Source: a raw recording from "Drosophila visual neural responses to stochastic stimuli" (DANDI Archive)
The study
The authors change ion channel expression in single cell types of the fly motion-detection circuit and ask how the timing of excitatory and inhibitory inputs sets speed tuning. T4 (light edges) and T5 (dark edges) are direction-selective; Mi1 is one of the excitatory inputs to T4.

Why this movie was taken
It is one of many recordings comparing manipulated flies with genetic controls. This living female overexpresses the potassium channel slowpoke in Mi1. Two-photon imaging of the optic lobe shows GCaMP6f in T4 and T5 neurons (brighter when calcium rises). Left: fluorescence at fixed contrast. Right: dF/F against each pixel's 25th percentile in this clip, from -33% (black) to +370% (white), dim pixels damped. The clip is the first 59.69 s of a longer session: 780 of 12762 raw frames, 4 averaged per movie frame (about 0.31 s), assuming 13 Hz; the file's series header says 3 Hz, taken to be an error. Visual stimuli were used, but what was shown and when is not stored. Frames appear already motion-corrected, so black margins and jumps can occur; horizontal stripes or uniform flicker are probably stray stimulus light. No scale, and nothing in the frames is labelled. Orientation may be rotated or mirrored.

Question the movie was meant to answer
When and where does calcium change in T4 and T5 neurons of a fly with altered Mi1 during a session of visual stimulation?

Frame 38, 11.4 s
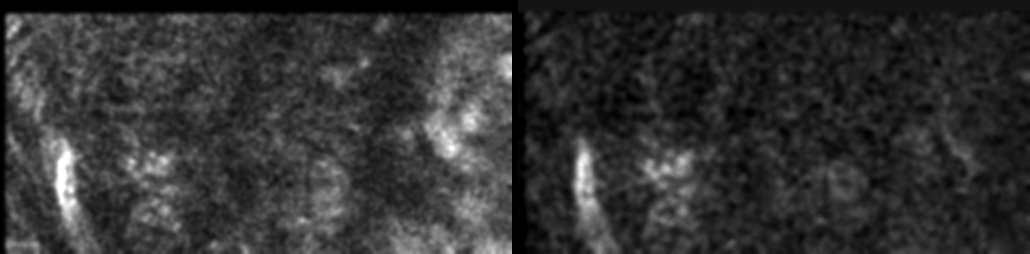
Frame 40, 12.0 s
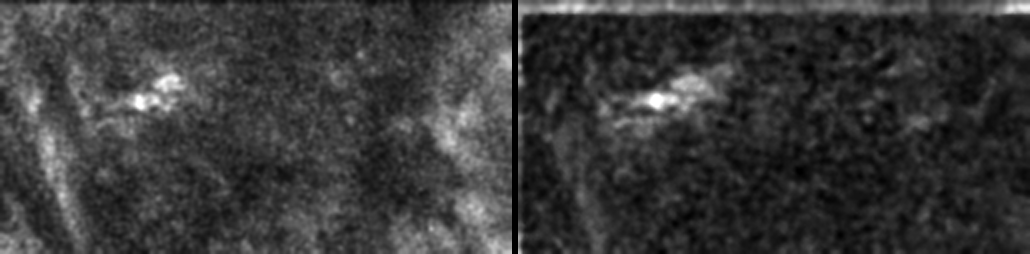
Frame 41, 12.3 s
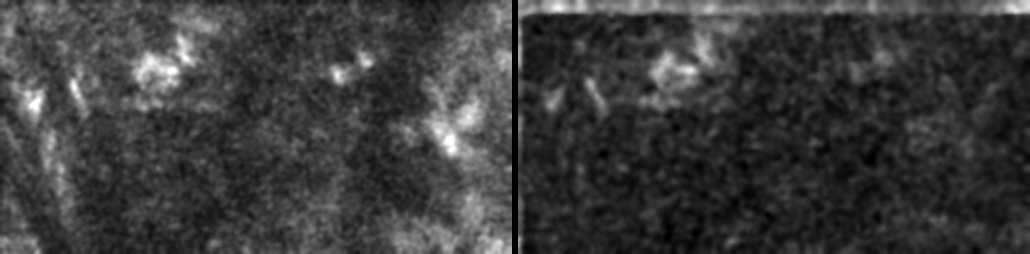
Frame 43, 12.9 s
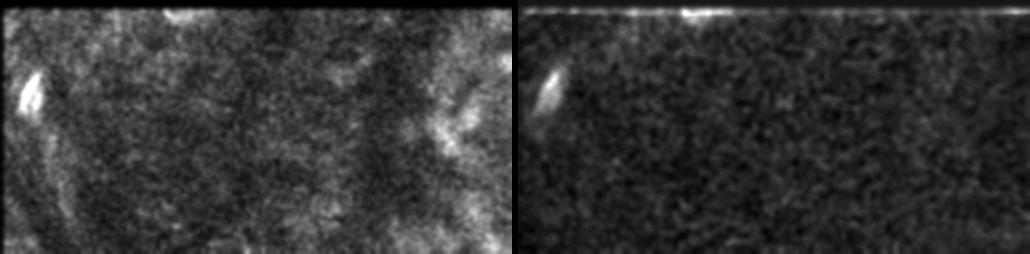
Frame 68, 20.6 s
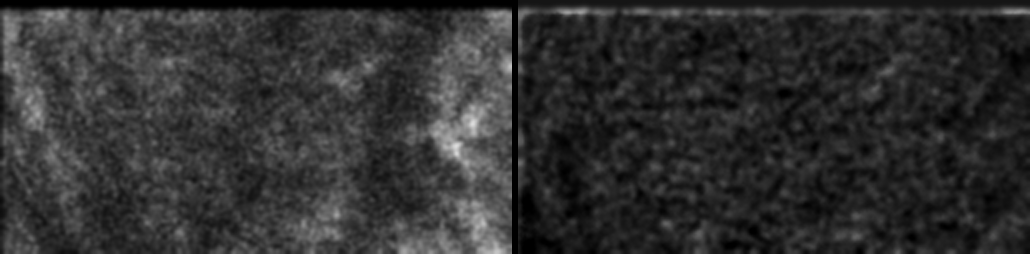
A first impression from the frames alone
A third, gap-side strip seems to respond in both sweep directions, each time the wave reaches its level. Seen: besides the two strips that alternate with direction, a weaker patch beside the gap rises at 11.4 and 23.7 s, level with the main cluster. Nearby processes brighten at 35.4 s, mainly in fluorescence, when the opposite sweep reaches that level. A pair of gap-side spots farther along sharpens at 12.3, 34.5 and 45.8 s, when the wave is near their level, with small dF/F at 12.3 and 34.5 s. The notes put these spots down to focus, but the repeated match in level with the wave is not predicted by a focus change alone. Known: T4/T5 terminals fill four lobula plate layers, two for each motion axis. Inference: this could be a layer tuned to the orthogonal axis and weakly driven by both directions. If the region beyond the gap is cell bodies behind the lobula plate, the gap-side strip is probably the layer 3/4 side and the two alternating strips layers 1 and 2. The spots are also bright at rest, so focus is still a live explanation.

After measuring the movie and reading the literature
A third strip answers edges moving both ways
In a fly's motion-detecting brain region, two strips each prefer one of two opposite movements, and a third, fainter strip contains a pair of spots that brightened in all four sweeps reaching them, two in each direction, although why they do so was not tested.

What cannot be tested comes first: the clip holds no known orthogonal motion, so the idea that the gap-side strip prefers the other axis rests on inference, and the control flies were imaged without separable strips, so nothing can be said about the channel manipulation.

What is seen is narrower than the first reader's title. Two strips prefer opposite sweeps. Beside the gap, a pair of spots brightened in 4 of 4 passages reaching it, two in each direction, at the frames the wave predicts. The rise survives regression of light, shift and the appearance of non-responding tissue, with either choice of quiet frames. One of the four came without any tissue shift. Focus is therefore an unlikely cause. The rest of the strip is less consistent: the lower patch responds in 3 of 5 passages, the middle in 5 of 5 or 3 of 5 depending on the quiet frames, and the upper-middle hardly at all.

Several measurements count against a clean two-way strip. Its direction index is +0.24, with an interval from 0.00 to 0.47, not separable from strip A at +0.38. The gap also rises slightly in 4 of 5 passages; with the gap subtracted the strip passes in 4 of 5, and with the zone next to strip B subtracted in 2 of 5. Tissue beyond the gap reached z 5.2 in one passage.

In favour, in three flies of this genotype the third zone shows the same spots for opposite sweeps of like polarity, in 6 of 6 comparisons after removing resting brightness, while strip B gives negative values in 6 of 6 and strip A in 4 of 6. Some of the six are weak (0.12 to 0.56), and downward sweeps of unlike polarity also match, so sorting by polarity is not shown. Light and dark edges are themselves inferred from stray light.

The data handling is an unlikely source. There is no projection across depth; four raw frames are averaged, which blurs the wave over 0.3 s and cannot place a response at fixed spots in both directions. I used the left fluorescence panel, so the dF/F baseline does not enter. Saturated pixels were rare in the strip (55 over all frames). Stored motion correction leaves residual shifts, tested above. Only the first minute of a longer session was seen.

A second fly has a two-way zone, a third leans one way. The nearest paper opened, PMC8769539, maps layers tuned to up and down; weak off-axis responses there would be expected. The source paper could not be opened. The spots are real, the likely reason is ordinary, and it remains unproven.

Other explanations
1. Terminals with a mild preference for the upward sweep, or up and down subtypes mixed in one strip: 0.25. For: index +0.24; middle region above noise only in upward sweeps with the wider quiet set; rec_15983398 biased to one direction. Against: the spots respond similarly both ways.
2. Scatter or stray signal from A/B or the screen: 0.10. For: gap above null in 4 of 5; zone x 245-270 as bright as or brighter than C in P3 and P4; P4 C not above gap. Against: the spots are compact and at fixed places; C exceeds the gap in 4 of 5 passages.
3. Focus or tissue movement: 0.05 for the spots. For: shifts of 2-4 px at P1, P3, P4; spots bright at rest. Against: no shift at f80 (P2); survives regression with two quiet sets and matched frames (30-43% against a 7-15% spread). Movement perpendicular to the image was only approximated from other tissue.
4. Passing axons or other labelled processes: 0.10. Not excluded.
5. Changed selectivity caused by slowpoke in Mi1 is a possible cause on top of these; controls give no test.

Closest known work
Nearest: PMC8769539 (passages opened). T4/T5 terminals imaged by layer; layers C and D tuned within about 60 degrees around up or down, A and B spanning over 120; C/D seen mainly at some depths. Same: separate layers with separate axes. Differs: I saw no statement about C/D answering horizontal edges both ways in the passages read. Left as new: only this example, in 2 to 3 flies.
PMC5582866 (passages opened): layer order, four subtypes.
PMC5047565 (passages opened): one region per cardinal direction, and regions shared by diagonal and related cardinal motion; gratings.
PMC7069908 (passages opened): review, one direction per layer, T4 for ON, T5 for OFF.
PMC13211874 (passages opened): sorts terminals by contrast, direction and layer using ON/OFF edges.

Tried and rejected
Library registration failed, replaced by whole-pixel cross-correlation. One test script returned nothing and was rerun in faster form. Raw column kymographs show broad brightening in f40-82 and f110-157, judged stimulus light. My first statement that C lies behind a silent trough was wrong: x 245-270 is above its null in all five passages. My first statement that C is nearly balanced relied on a noise-diluted index and is withdrawn. The claim that C sorts by polarity more than direction is reduced to a positive same-polarity match. Pooled index maps in the controls gave no strips.

